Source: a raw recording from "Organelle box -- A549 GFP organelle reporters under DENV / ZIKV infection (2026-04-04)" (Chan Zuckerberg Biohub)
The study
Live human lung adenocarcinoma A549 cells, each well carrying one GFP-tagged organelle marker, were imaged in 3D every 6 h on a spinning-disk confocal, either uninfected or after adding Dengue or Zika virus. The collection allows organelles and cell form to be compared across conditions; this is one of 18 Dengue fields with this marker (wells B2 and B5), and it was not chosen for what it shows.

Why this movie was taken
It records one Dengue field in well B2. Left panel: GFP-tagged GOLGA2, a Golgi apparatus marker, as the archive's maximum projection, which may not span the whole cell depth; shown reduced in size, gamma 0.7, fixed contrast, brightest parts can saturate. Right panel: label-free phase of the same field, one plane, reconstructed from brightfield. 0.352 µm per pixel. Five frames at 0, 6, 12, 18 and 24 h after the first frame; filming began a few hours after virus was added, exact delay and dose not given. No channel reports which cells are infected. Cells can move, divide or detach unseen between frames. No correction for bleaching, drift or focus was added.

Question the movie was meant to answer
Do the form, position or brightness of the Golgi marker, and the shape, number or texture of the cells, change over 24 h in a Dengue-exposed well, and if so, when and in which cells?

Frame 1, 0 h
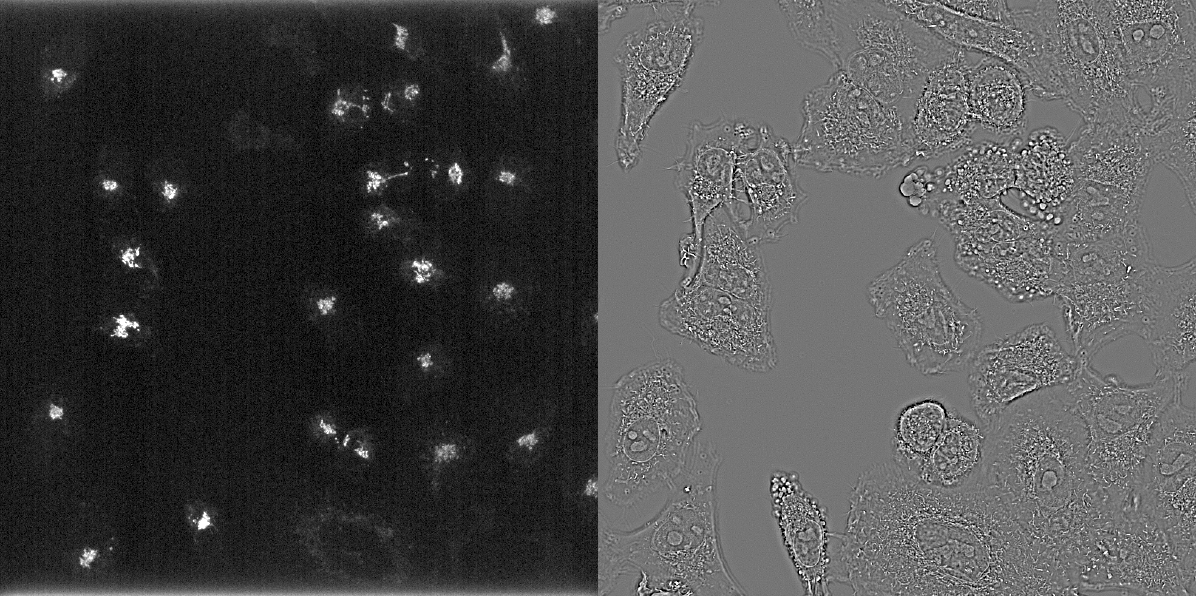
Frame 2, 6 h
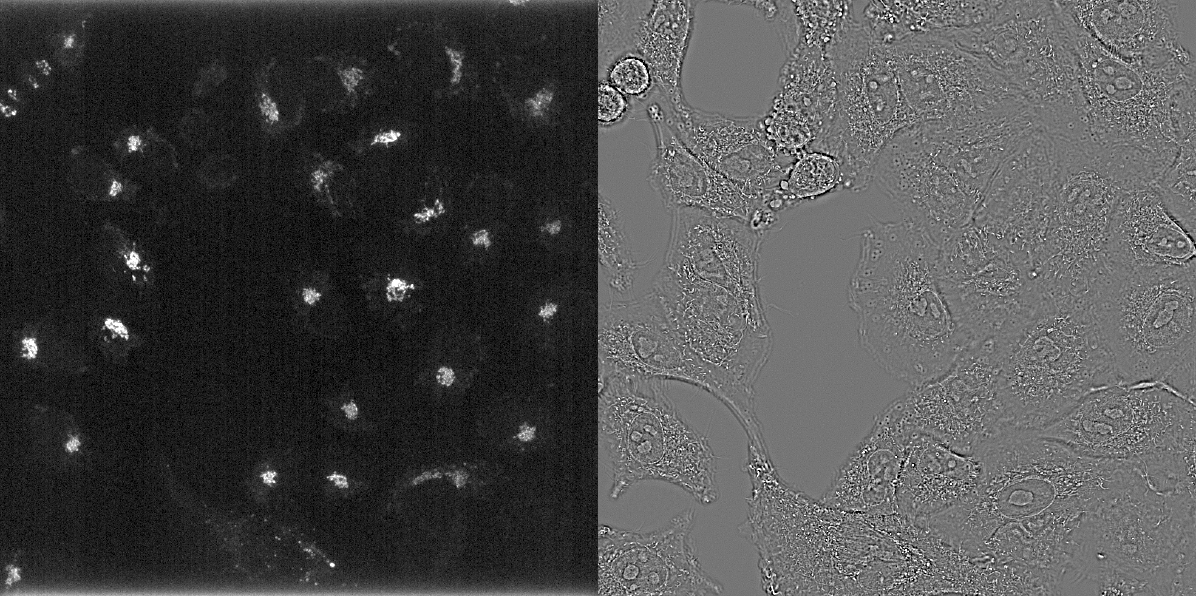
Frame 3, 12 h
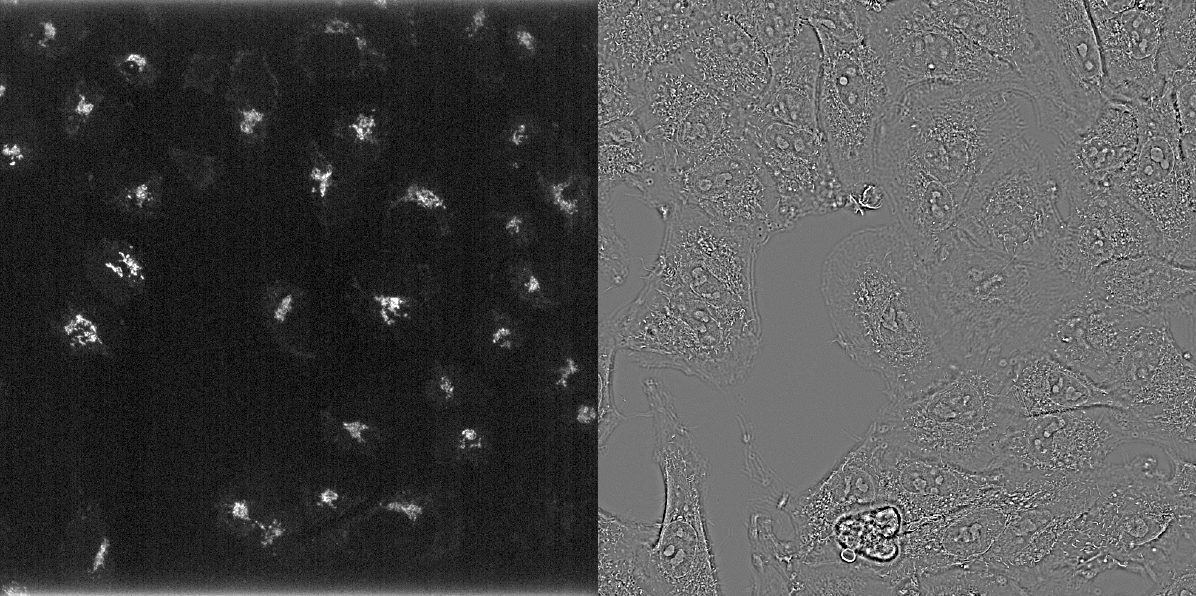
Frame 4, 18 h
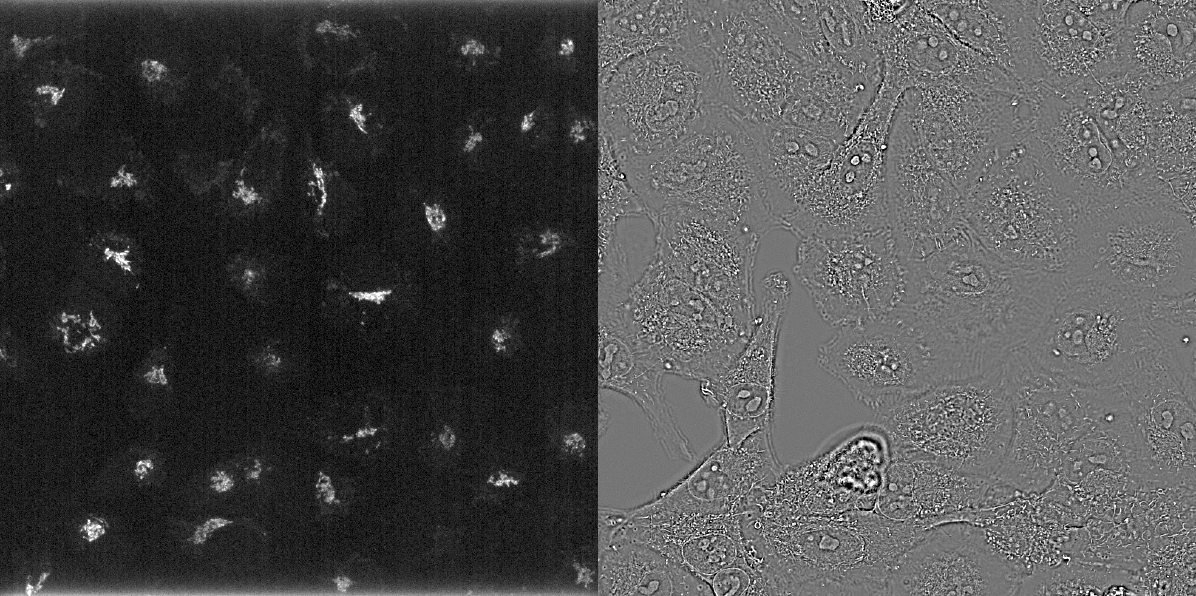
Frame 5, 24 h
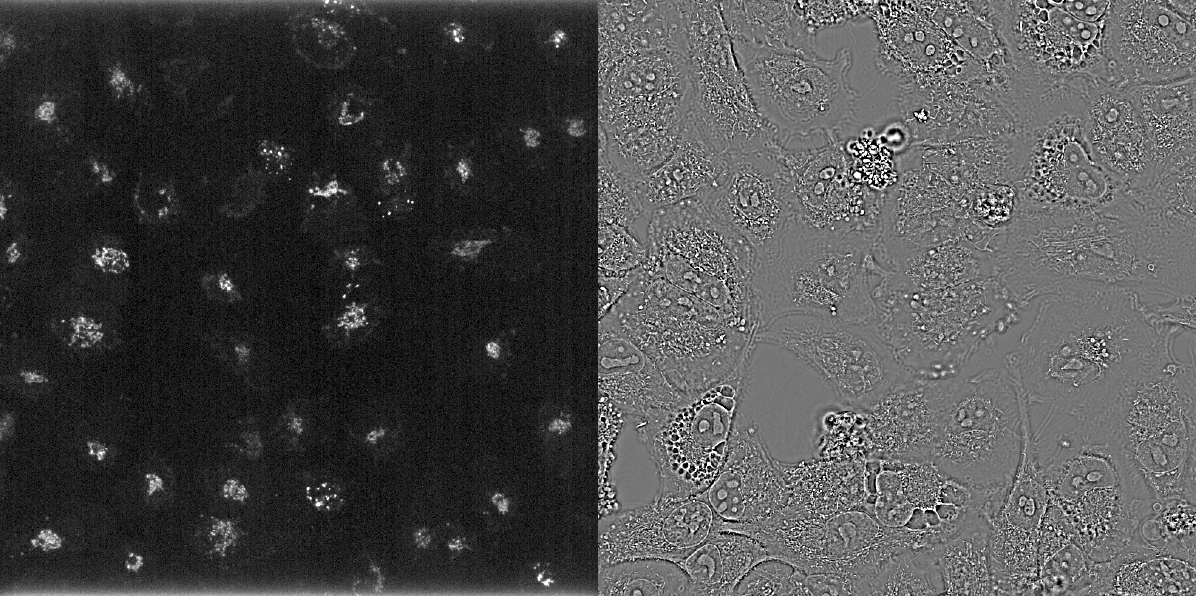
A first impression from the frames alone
The vacuolated cells may be in two states: round foam with a compact Golgi, and angular clear spaces with Golgi puncta. Seen: beside the gap and at upper right, clear rounded vacuoles pack the cytoplasm around the nucleus and GOLGA2 stays a compact knot. In the lower cell the clear spaces are fewer, larger, angular or slit-like and partly at the cell margin, and GOLGA2 is a scatter of bright separate dots like those in the dying clumps. Inference: the lower cell may be at a later stage of the same process (vacuoles fused, Golgi vesiculated) or may not be vacuolated at all, the spaces being retraction gaps between it and its neighbours as it begins to die. This weakens the earlier reading that vacuolation itself can go with either Golgi form.

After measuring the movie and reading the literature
Angular vacuoles do not reliably mean scattered Golgi
In Dengue-exposed lung cancer cells, 1 of 5 cells with large angular clear spaces had a clearly scattered Golgi and 0 of 11 with rounder or mixed vacuoles did, which is too few to support two linked states of vacuolated cells.

The first reader proposed two states of vacuolated cells at 24 h: round foam with compact Golgi, and angular clear spaces with scattered Golgi. The test that would settle it, a volume with membrane, ER, death and viral markers, cannot be run here.

The four named cells are described fairly. The three foam cells have a Golgi in two pieces within about 2 µm; the lower cell has eight bright beads, 41% in the largest, Rg 3.7 µm, and is the widest of 16 cells at every threshold tried. Its Golgi was one body at 12 h and nearly so at 18 h, when it had no clear spaces. Both changes arose within 6 h.

The general rule is not supported. Across four Dengue fields in two wells, 1 of 5 cells with angular or rim spaces had a clearly scattered Golgi, against 0 of 11 others (p 0.31). Two angular cells, in DENV_2 and DENV2_0, are not scattered at any threshold. A third is one piece at the usual threshold but breaks into eight at the strictest, where the count becomes 2 of 5 against 0 of 11 (p 0.08). The angular group leans toward fragmentation at all settings (lowest p 0.05, uncorrected), as does circularity (p 0.07). A weak association is therefore possible. Vacuole shape is also mixed within cells. The cells were hand-picked and sorted unblinded.

What happened in the lower cell is untested. I favour retraction or early death, about 0.5, one of the reader's own alternatives: the spaces hug nucleus and margin, and similar rims surround contracted cells in two Dengue fields and one Zika field, one apparently rounding up later. Against this, the Zika rim cell kept a one-piece Golgi. A later stage of vacuolation remains about 0.3.

Imaging limits: the maximum projection can overlay or omit Golgi pieces and saturation clips bead cores, but neither readily makes eight separate beads from a ribbon seen earlier. The single phase plane could make open gaps look like vacuoles. Foam cells were seen in all four Dengue fields and not in one uninfected or one Zika field, too few for specificity. Golgi pieces were slightly more numerous in Dengue and Zika fields than in the single control.

No paper accompanies the data. The nearest opened, PMC8648732, already reports GM130 expansion or fragmentation after Dengue and Zika infection; vacuolation by Zika is also known. What remains is one live cell's sequence. The earlier reading, that vacuolated cells can have different Golgi forms, stands.

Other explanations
1) Later stage of the same vacuolation (vacuoles fused, Golgi vesiculated). For: mixed small and large vacuoles, and the consistent though non-significant lean of angular cells toward more pieces. Against: angular cells at DENV_2 (445,156) and DENV2_0 (228,74) are not scattered at any threshold tested; no foam stage was recorded in the lower cell, though 6 h spacing could miss it. About 0.3.
2) Golgi scatter and clear spaces independent. For: of 9 Dengue-field Golgi objects at 24 h flagged as dispersed (6 or more pieces, largest under 60%), only the lower cell itself has large clear spaces; most are in attached cells without them. Caution: one of the 9 is a granular clump bordering a vacuolated cell, and the detector skips field edges. About 0.15.
3) Projection, saturation or focus: under 0.05 for the beads; not excluded for the nature of the spaces.
4) Mitotic Golgi breakdown: nuclear outline and nucleoli persist. About 0.02.

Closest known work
Nearest opened: PMC8648732 (passages): Dengue and Zika infection expand or fragment GM130 (GOLGA2) staining in BHK-21, Vero E6 and mosquito cells, shown at 48 h. Same marker and virus; fixed cells, not A549, no vacuole scoring. What is left as new: only a live within-cell sequence in one A549 cell, with infection unmarked.
PMC7508361 (passages): Zika, caspase-independent paraptosis-like vacuolation in human myoblasts; different virus and cells, no Golgi form in passages read.
PMC9555206 (passages): vacuoles in 217 of 247 Zika-infected neural progenitors; no Golgi comparison in passages read.
PMC8121593 (passages): Dengue exposure vacuolates blood monocytes, tied to TNF-alpha; no Golgi.
PMC5470047 (Monel et al. 2017, Zika vacuolation and paraptosis-like death, cited): not in the open collection, so not checked for Golgi form.
PMC6385239 (not opened, abstract only): drug-induced vacuoles from dilated ER and mitochondria.

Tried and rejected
Automatic vacuole size and elongation against Golgi form: no relation; circularity: weak trend. Segmentation is crude and cells hand-picked; a second version merged dark areas and was not used.
Robustness over 3 thresholds and 2 radii: lower cell always the widest; group lean in the claimed direction, never below p 0.05 after rounding (lowest 0.05, uncorrected).
Whole-field test at 24 h: strictly dispersed objects 2/34, 0/38, 2/48, 1/38 in Dengue fields, 0/28 uninfected, 2/32 Zika. But median pieces were 2, 2, 2, 3 in Dengue and 2 in Zika against 1 uninfected, and median largest piece 0.90, 0.96, 0.95, 0.69 and 0.91 against 1.00. This modest general loosening could be infection, crowding or fading signal; one control field cannot decide. An uninfected field had 1/16 dispersed at 0 h.
Second uninfected (B4) and second Zika (B6) wells not opened (movie limit).

